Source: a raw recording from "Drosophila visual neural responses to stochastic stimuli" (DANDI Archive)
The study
The authors altered ion channel expression in single cell types of the fly motion-detection circuit and asked how the timing of excitatory and inhibitory inputs relates to the speed tuning of motion detection. T4 cells, selective for moving light edges, receive excitation from Mi1 and Tm3 and inhibition from Mi4 and CT1.

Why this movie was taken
It is one of many recordings of identified cell types in control and manipulated flies, collected to measure their visual response dynamics. Here Tm3 neurons in the optic lobe of a living female fly, with RNAi against the potassium channel slowpoke in Tm3, express GCaMP6f (brighter when calcium rises). Two-photon imaging, 930 nm excitation; one greyscale fluorescence panel. The clip lasts 59.69 s (195 frames, about 0.31 s apart), an excerpt from a longer session; each frame averages 4 raw frames, so fast changes are blurred. Times assume 13 Hz; the file's series header says 3 Hz, taken to be an error. Visual stimuli were used in the session, but what was shown during this clip, and when, is not stored. Frames appear already motion-corrected (black margins or jumps possible), are lightly smoothed and have fixed contrast; bleaching is uncorrected. Horizontal stripes or uniform flicker are probably stray stimulus light. No scale; no structures are labelled.

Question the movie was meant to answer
Does the fluorescence of these Tm3 neurons change over time during the session, and if so, where and with what time course?

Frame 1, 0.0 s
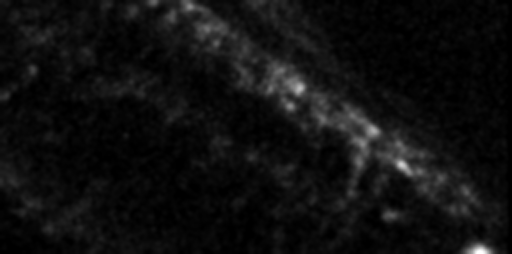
Tm3 neurons carry the ON (brightening) signal through the fly's medulla. From other work, each collects input from the lamina cell L1, whose glutamate is thought to help invert the signal so that Tm3 depolarises when light increases; GABA inhibition and other synapses share this job [PMC6845231]. Its axon then releases acetylcholine onto T4 dendrites in medulla layer M10 before continuing to the lobula. Tm3 and Mi1 supply T4's excitation, which T4 weighs against inhibition from Mi4 and CT1, so the timing of Tm3's calcium and transmitter release matters for speed tuning. Here RNAi targets slowpoke, the BK-type potassium channel opened by calcium and depolarisation together. Losing it should weaken repolarisation and perhaps prolong or enlarge calcium signals, though one clip without a matched control cannot show that.

At the start, GCaMP6f outlines a continuous layer of Tm3 arbors packed side by side, with brighter puncta that are probably varicosities or terminals. A process runs from the layer toward a fainter stratum lying parallel to it, probably a Tm3 trunk joining arbors at two depths. Faint strands run along the layer's other face. Tm3 dendrites in M1 and M5 and outputs in M9/M10 would give such strata, and the strands would then be axons heading for the lobula, so the bright layer is probably M9/M10, though nothing labels it. The very bright spot at the edge of the field may be a cell body or thick neurite. Puncta brightness mixes calcium with the amount of indicator and membrane, so this frame gives only a baseline.

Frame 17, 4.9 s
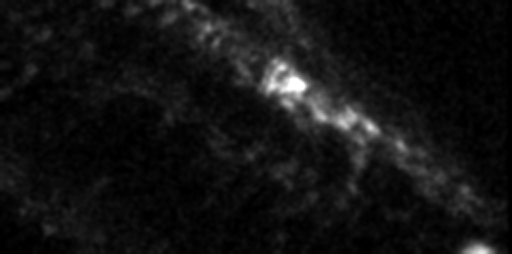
A local group of Tm3 arbors probably takes on calcium in repeated short bursts, the largest at the end of this interval, while both ends of the layer stay dim. The main punctum of the brightest cluster rises at 0.9, 2.5 and 3.7 s, each time with its neighbours, and falls back in between. By 4.9 s the cluster and the arbors from there to the exiting process brighten together within about 0.6 s, and part of the cluster saturates the display. Because Tm3 neurons are arranged roughly retinotopically, such a patch would fit light increasing in one part of visual space, relieving inhibition so that the terminals depolarise and calcium channels open. Spontaneous activity is also possible, since the stimulus timing is unknown.

The dimming farther along the layer is less trustworthy. Between 1.5 and 2.5 s a bright punctum there fades along with a second thin process and an isolated spot below the layer, which suggests that the tissue shifted in depth. The cluster's rises are harder to explain that way, because the remaining process looks much the same from 4.0 to 4.9 s.

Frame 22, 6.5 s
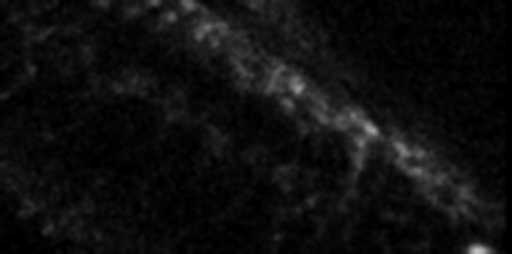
The active group of Tm3 arbors probably cleared most of its extra calcium within about 0.6 s. The bright cluster and the arbors running to the exiting process fade steeply from 4.9 to 5.5 s, while both ends of the layer and the process itself stay nearly unchanged. This supports a brief local calcium transient over a loss of focus across the whole layer. As the terminals repolarise, calcium channels would close and pumps would remove the calcium, with GCaMP6f's own unbinding slowing the visible decay. So recovery is still quick despite slowpoke RNAi, perhaps through other potassium channels or residual slowpoke, though without a control this cannot show whether it is slower than normal.

One punctum in the cluster brightens again at 5.8 s, more than its neighbours, then fades by 6.5 s. This may be a smaller second calcium rise in one terminal, but the cluster's outline also changes between frames, so slight tissue movement could contribute.

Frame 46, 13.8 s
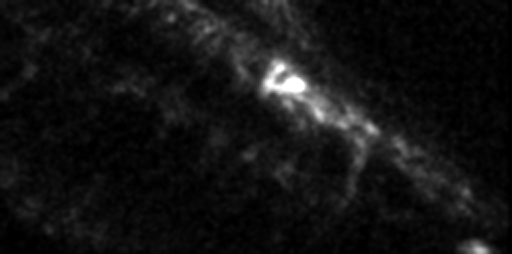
The same local group of Tm3 arbors probably undergoes two more large calcium rises, the second the strongest so far. The main punctum stays near or modestly above its resting level from 7.7 to 10.5 s, then by 10.8 to 11.1 s it saturates the display while the arbors toward the exiting process brighten with it. It declines unevenly, with a shoulder at 11.7 to 12.0 s, and is dim at 12.6 s. From 13.5 to 13.8 s, within one frame, the whole cluster jumps again and saturates over about twice the area seen at 4.9 s, so the true peak is hidden. Both ends of the layer stay dim.

Faint strands along the layer's outer face brighten with the cluster, as expected if they are axons of the same cells. A shift in depth alone would hardly select these parts, although the edge spot's dimming at 13.2 to 13.5 s shows that the tissue moved. The bursts would fit light increasing in that part of visual space and opening calcium channels in a few neighbouring Tm3 cells, or spontaneous activity. Weak repolarisation after slowpoke loss might enlarge them, but that needs a control.

From 8.6 to 10.8 s the base of the exiting process, the arbors beyond it, a second thin process and an isolated spot all brighten, so depth drift probably contributes there.

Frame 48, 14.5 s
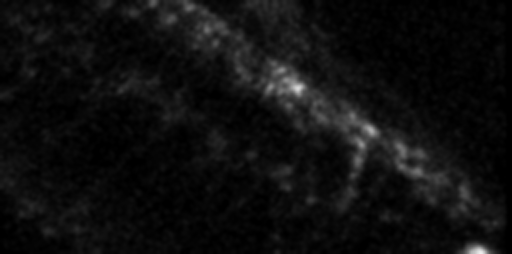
The active Tm3 arbors probably clear most of this larger calcium load within about 0.7 s, nearly as fast as after the smaller event at 4.9 s. The cluster fades roughly in place. Its thinner outer part and the arbors toward the exiting process are already dimmer by 14.2 s, while the largest punctum still saturates the display, then drops steeply by 14.5 s. That lag may mean this terminal started with more calcium, but saturation hides its early decay. Closing calcium channels, pumps and exchangers would bring calcium down, with GCaMP6f unbinding adding its own delay. Slowpoke knockdown therefore does not leave calcium high for seconds here, though a subtler slowing cannot be judged without a control.

Arbors beyond the exiting process brighten modestly by 14.2 s and remain brighter at 14.5 s. This could be weak activity in neighbouring columns, but the edge spot brightens too, so a small depth shift is at least as likely and may exaggerate the cluster's fading.

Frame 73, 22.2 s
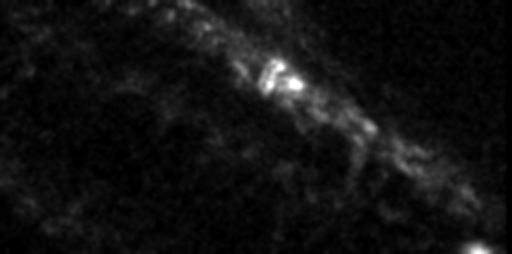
The active Tm3 arbors probably take on calcium in different combinations within this interval. First a punctum near the layer's far end brightens steeply at 16.9 s, with a patch of the fainter stratum near it. One frame later, at 17.2 s, the original cluster's punctum and two spots in the band toward the exiting process saturate together, while the hooked arbor beside the punctum rises only modestly. All are down by 18.2 s. At 22.2 s the combination changes: the hooked arbor and punctum saturate while the band stays dim. So these are probably separate terminals of neighbouring Tm3 cells, each with its own drive. Between these events the punctum rises and falls several times, clearly at 18.5 and 20.9 s, without staying high.

A patch of the fainter stratum lying directly beneath the cluster roughly doubles in brightness at 17.2 s. Arbors at two depths in one sector rising together are what calcium throughout a Tm3 cell, driven through its column of inputs, would give. The exiting process and edge spot do not brighten with the events, so a depth shift alone is unlikely.

The order, far end first and cluster about 0.3 s later, would fit a pattern changing or moving across visual space, but unrelated spontaneous events could look the same.

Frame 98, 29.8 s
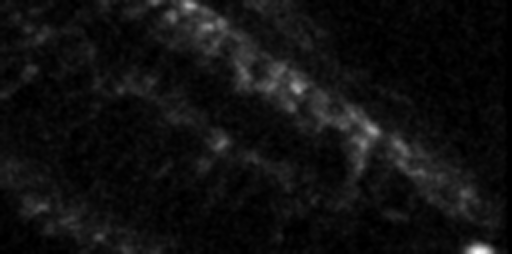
The same Tm3 arbors probably fire off a burst of four calcium rises in about 4 s. After the 22.2 s event clears by 23.1 s, the punctum and hooked arbor saturate at 23.7 to 24.0 s, again at 24.9 s, again at 26.2 s, and more weakly at 27.4 to 27.7 s, roughly 1.2 s apart. The saturated area shrinks through the series, so the later loads are probably smaller. Only the third spreads strongly into the band toward the exiting process, so the membership of the active group changes from one rise to the next.

Between rises the punctum falls by about half within 0.3 to 0.9 s but stops above its resting level, which it regains only at 28.3 s. New calcium evidently enters before the last is fully cleared, or before GCaMP6f has released it. Extrusion still works within about a second under slowpoke RNAi. A repeated stimulus could drive such a train. A burst of intrinsic firing, which weak repolarisation might favour, could look the same.

The edge spot dims from 23.4 to 24.0 s, so movement accompanies the first rise but not the next three. By 29.8 s the fainter strata and the layer's far end brighten modestly together, which suggests a depth shift more than responses in many columns.

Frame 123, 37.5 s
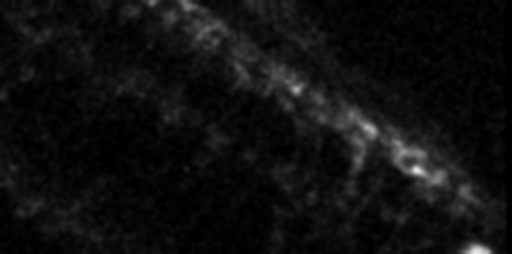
Tm3 arbors in different parts of the layer probably raise their calcium at different times, so the activity is not confined to the original cluster. At 32.6 to 32.9 s the cluster's punctum and the band toward the exiting process saturate together, then fade by 33.5 s. At 33.8 to 34.2 s the balance moves: the band and the base of the process brighten more than the cluster, and the base saturates. At 35.1 to 35.4 s the punctum and hooked arbor rise again while the band lags behind. All fall by 36.3 s. Then, by 37.5 s, a looped group beyond the process brightens strongly while the cluster stays dim. The process and edge spot change little at that moment, so calcium entry explains the loop better than a depth shift.

Given Tm3's rough retinotopy, neighbouring cells may be seeing light increases at different moments, as with a changing or moving pattern, though independent spontaneous events remain possible. The cluster's falls, each within about a second, again argue against seconds-long calcium retention under slowpoke RNAi.

The fainter strata dim by 31.4 s without the layer following, which fits the depth shift suspected at 29.8 s.

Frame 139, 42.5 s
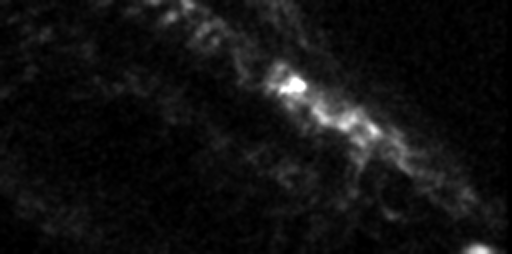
Tm3 arbors probably undergo three separate calcium rises here, in changing combinations. A punctum near the layer's far end flares at 39.1 s, and one frame later the original cluster's punctum saturates with the band toward the exiting process brightening beside it. This repeats the far-end-then-cluster order seen at 16.9 to 17.2 s. At 41.2 to 41.5 s the punctum saturates with little response in the band. It falls to near rest by 42.2 s, then at 42.5 s it saturates again, and this time the band brightens within the same frame as a continuous winding line up to the base of the process, while the hooked arbor stays fairly dim.

So the cluster does not pass its activity slowly along the layer. Rather, the punctum and band can be driven separately or together, probably because they belong to neighbouring Tm3 cells with partly shared input. A changing or moving pattern would do this, as could spontaneous activity. The edge spot dims at 39.1 to 39.4 s, so movement accompanies the first rise, but it is steady through the other two.

Earlier, the looped group beyond the process loses most of its signal within about a second, by 38.5 s, extending the evidence for quick calcium clearance under slowpoke RNAi to other arbors.

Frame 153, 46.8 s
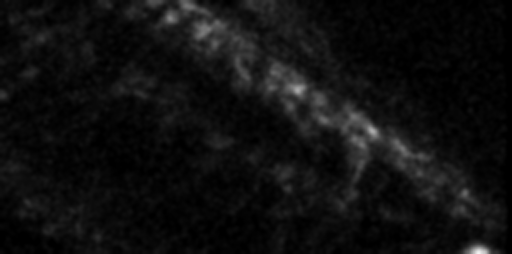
The active Tm3 arbors probably clear one calcium load, then take on another within about 3 s of the last peak. The original cluster and the band toward the exiting process fade from 42.5 to 44.6 s, with a smaller return of the punctum at 43.7 s. Both then rise steeply between 44.9 and 45.2 s, within one frame, when the main punctum and the middle of the band saturate. They fall within 0.6 s and are near baseline at 46.8 s. Closing calcium channels and extrusion evidently restore these terminals fast enough to respond again within seconds despite slowpoke RNAi, though without a matched control this does not show normal kinetics.

As the cluster fades, the punctum near the layer's far end flares for about one frame at 45.8 s, its strongest response so far, after a weaker rise at 43.7 to 44.3 s. Here the cluster leads the far end by about 0.6 s, the reverse of the order at 16.9 and 39.1 s, so no fixed wave runs along the layer. Patterns changing differently across visual space would fit, as would independent spontaneous events.

A second thin process appears briefly at 43.1 s and the edge spot dims at 44.6 s, so the tissue moves in depth. However, the edge spot is similar at 44.0, 45.2 and 45.8 s while cluster and far end differ greatly, favouring calcium.

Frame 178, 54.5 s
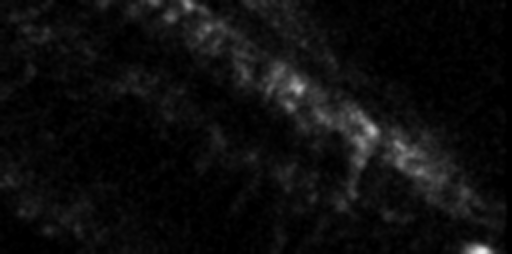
Tm3 arbors in the original cluster probably respond strongly once more at the start of this interval, then mostly rest. At 47.4 s the main punctum saturates and the hooked arbor brightens, with a weaker rise in the near part of the band, and the punctum is down by more than half 0.3 s later. From about 48 to 50.5 s calcium stays near resting level. Moderate rises follow at 50.8 to 51.1 s and 52.9 s, and at 53.8 s the punctum again briefly saturates together with a brighter hooked arbor, fading by 54.5 s.

The looped arbors beyond the process brighten from 50.2 to 51.1 s, but a second thin process and an isolated spot below the layer appear with them, so a depth shift probably contributes. The edge spot dims at 53.5 s and partly at 53.8 s, so a little movement accompanies the last rise too.

The quieter stretch could mean weaker light drive to these cells or a pause in spontaneous activity. The cluster returns to about the same low level between events as it did in the first 10 s, which argues against lasting calcium build-up under slowpoke RNAi, although bleaching could hide a small rise.

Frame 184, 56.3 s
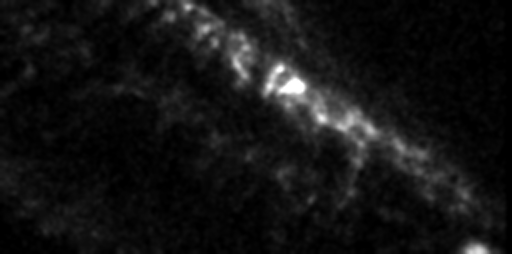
Tm3 arbors on both sides of the original cluster probably take on calcium almost together, in the broadest response so far. The cluster's punctum and hooked arbor first brighten modestly at 55.1 to 55.4 s and fade by 56.0 s, perhaps a weak local response. Within the next 0.3 s the punctum saturates, and the hooked arbor, the band toward the exiting process and a looped arbor on the cluster's other side all rise steeply. That looped arbor had shown only weak rises before, the clearest at 22.2 to 24.0 s.

The exiting process, its base and the edge spot change little at this moment, so a depth shift is an unlikely cause. The strands on the layer's outer face and the patch of fainter stratum beneath the cluster brighten too, as expected if calcium rises along whole Tm3 cells. Any order among the arbors is hidden within one frame. Shared timing suggests that several neighbouring cells were driven together, as by a broader light increase, though synchronous spontaneous activity remains possible. The strong response after many earlier ones shows that these terminals remain excitable under slowpoke RNAi.

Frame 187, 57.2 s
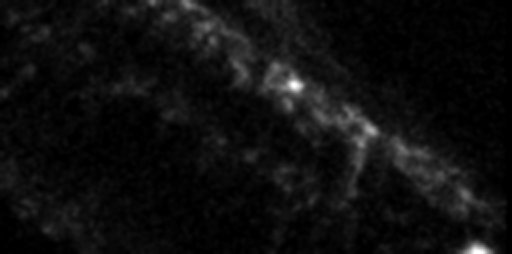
The Tm3 arbors probably reach the peak of this shared calcium rise by about 56.6 s, then clear most of it within about 0.6 s. The original cluster is still gaining at 56.6 s, when its saturated area widens and the hooked arbor brightens further, while the band toward the exiting process has already begun to dim. The looped arbor on the cluster's other side holds until 56.6 s, then fades with the rest. By 57.2 s only the main punctum stays bright, as it did after the 13.8 s event. It may have taken on more calcium or repolarised later than its neighbours, but saturation hides its early decay.

The exiting process and its base change little as the cluster fades, and the edge spot only fluctuates slightly, so movement contributes little here. The staggered changes among arbors favour calcium with its own timing in each terminal. Once more, slowpoke RNAi does not leave most arbors loaded for seconds.

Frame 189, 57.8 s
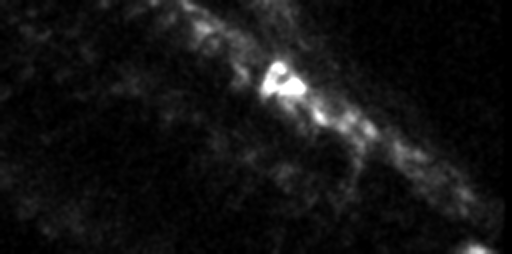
The same Tm3 arbors probably take on a second large calcium load only about 1.2 s after the 56.6 s peak, similar to the gaps in the 23.7 to 27.4 s burst. By 57.5 s the cluster's punctum and hooked arbor saturate together, and by 57.8 s the saturated area has widened to join them, the largest area so far, so calcium may still be climbing. In the band toward the exiting process, a spot near the cluster keeps brightening, while arbors closer to the process peak at 57.5 s and begin to fade. This again suggests separate terminals with their own timing.

The faint strands on the layer's outer face also reach their brightest. They have risen with the cluster at earlier events, so they are probably axons of the same Tm3 cells carrying the calcium rise rather than a sign of movement. The edge spot does dim at 57.5 s and the process weakens by 57.8 s, so some depth shift is likely, but not enough to explain saturation confined to the cluster. Quick re-excitation would fit a repeated light increase or a spontaneous burst. Weakened repolarisation under slowpoke RNAi could favour such repeats, but only a control could test that.

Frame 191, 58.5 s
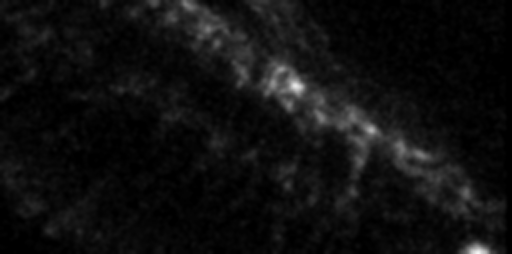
The Tm3 arbors probably clear most of this second load within about 0.7 s, so two large calcium rises roughly a second apart do not visibly prolong recovery. The hooked arbor and the band spot near the cluster are already well down by 58.2 s, while the main punctum still saturates. By 58.5 s only that punctum stands out. The edge spot and the arbors beyond the exiting process change little, which favours falling calcium over a depth shift, although the process sharpens slightly and some movement may contribute.

The punctum also faded last after the 13.8 and 56.6 s events. That terminal probably takes on more calcium or stays depolarised longer than its neighbours, but saturation prevents comparing their decay rates. Calcium channel closure, pumps and exchangers evidently still work quickly after close repeats under slowpoke RNAi. A slowing of tens of milliseconds, which could matter for T4 timing, would be hidden by frame averaging and GCaMP6f kinetics.

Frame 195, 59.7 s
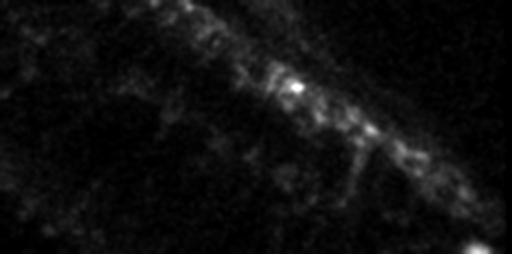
The Tm3 arbors probably take on a third large calcium load in quick succession, peaking at 58.8 to 59.1 s, about 1 s after the last. The main punctum saturates while the hooked arbor and the band spot near the cluster brighten with it, less than at 57.8 s. The hooked arbor is already easing by 59.1 s, and all have dropped by 59.4 s. The exiting process, its base and the edge spot change little, so this is not mainly a depth shift.

Peaks near 56.6, 57.8 and 59 s repeat the spacing of the bursts at 2.5 to 4.9 s and 23.7 to 27.4 s. A pattern repeatedly brightening this part of visual space could drive such short trains, or a spontaneous burst could. Over the whole clip the 1.2 s spacing is only weakly regular, so it is no clear rhythm. By 59.7 s the punctum brightens again almost alone, perhaps starting another rise, though the process changes shape and slight movement may contribute.

Over the clip, then, calcium changes in brief, mostly local events that usually clear within about a second. Whether slowpoke RNAi alters their size or timing needs matched controls and faster sampling.

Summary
Tm3 neurons carry light-increase signals to T4. From other work, L1's glutamate together with GABA inhibition makes them respond to brightening [PMC6845231]; depolarisation then opens calcium channels and the terminals release acetylcholine.

At 0.0 s GCaMP6f shows a layer of Tm3 arbors, probably M9/M10, with only modest differences in brightness. One cluster, often with the arbors toward the exiting process, then probably takes on calcium again and again. Its punctum peaks near 3.7, 4.9, 11.1, 13.8, 17.2, 22.2, 24.0, 24.9, 26.2, 32.9, 39.4, 41.5, 42.5, 45.2, 47.4, 53.8, 56.6, 57.8 and 58.8 s, with smaller rises between. Most loads fall by half within a second, as by 14.5 s, with no build-up at rest. Other arbors respond at their own times: a loop beyond the process at 37.5 s, and a far-end punctum at 16.9, 39.1 and 45.8 s. At 56.3 s arbors on both sides of the cluster rise together.

Calcium channel closure and extrusion therefore still work within about a second under slowpoke RNAi, but the missing matched control prevents any claim about what the knockdown changes.

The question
Yes, fluorescence changes over time, but why is only partly answered. The strongest changes lie in the cluster and the arbors toward the exiting process. Compare 0.0 s with 42.5 s, when the punctum and a continuous band are bright, and 56.3 s, when arbors on the other side join. Half-rises take about 0.3 to 0.6 s and most half-falls 0.3 to 0.9 s, at irregular intervals. Faint strands outside the layer and a patch of the fainter stratum beneath the cluster rise with it, while the edge spot does not, which favours calcium in a sector of Tm3 cells over depth shifts, though movement contributes at times. Two control clips and one other slowpoke RNAi clip show arbors rising for several seconds about every 10 s instead. The irregular pattern here is therefore not general to the knockdown and may reflect a different stimulus. Saturation hides peak sizes, frame averaging hides fast kinetics, and unknown stimulus timing leaves evoked and spontaneous activity unresolved.

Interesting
1. The active group changes membership. Punctum and band saturate at 17.2 s with little hooked arbor; punctum and hooked arbor at 22.2 s with little band; the punctum nearly alone at 41.5 s. These are probably neighbouring Tm3 cells with partly separate input. Confidence is good in the differences, low in the cause. Labelling single Tm3 cells and mapping their receptive fields with logged stimuli would test this.

2. The far-end punctum leads the cluster by about 0.3 s at 16.9 and 39.1 s but follows it by about 0.6 s at 45.2 to 45.8 s. A pattern moving or changing in different directions would do this, but three pairs may be chance. Comparing logged moving edges with full-field flashes and darkness would separate these.

3. Short trains with gaps near 1.2 s occur at 2.5 to 4.9, 23.7 to 27.4 and 56.6 to 58.8 s. They could follow a stimulus or arise from bursts favoured by weak repolarisation. Across the clip the spacing is only weakly regular, so confidence is low. Recording in darkness, with and without RNAi, would test it.

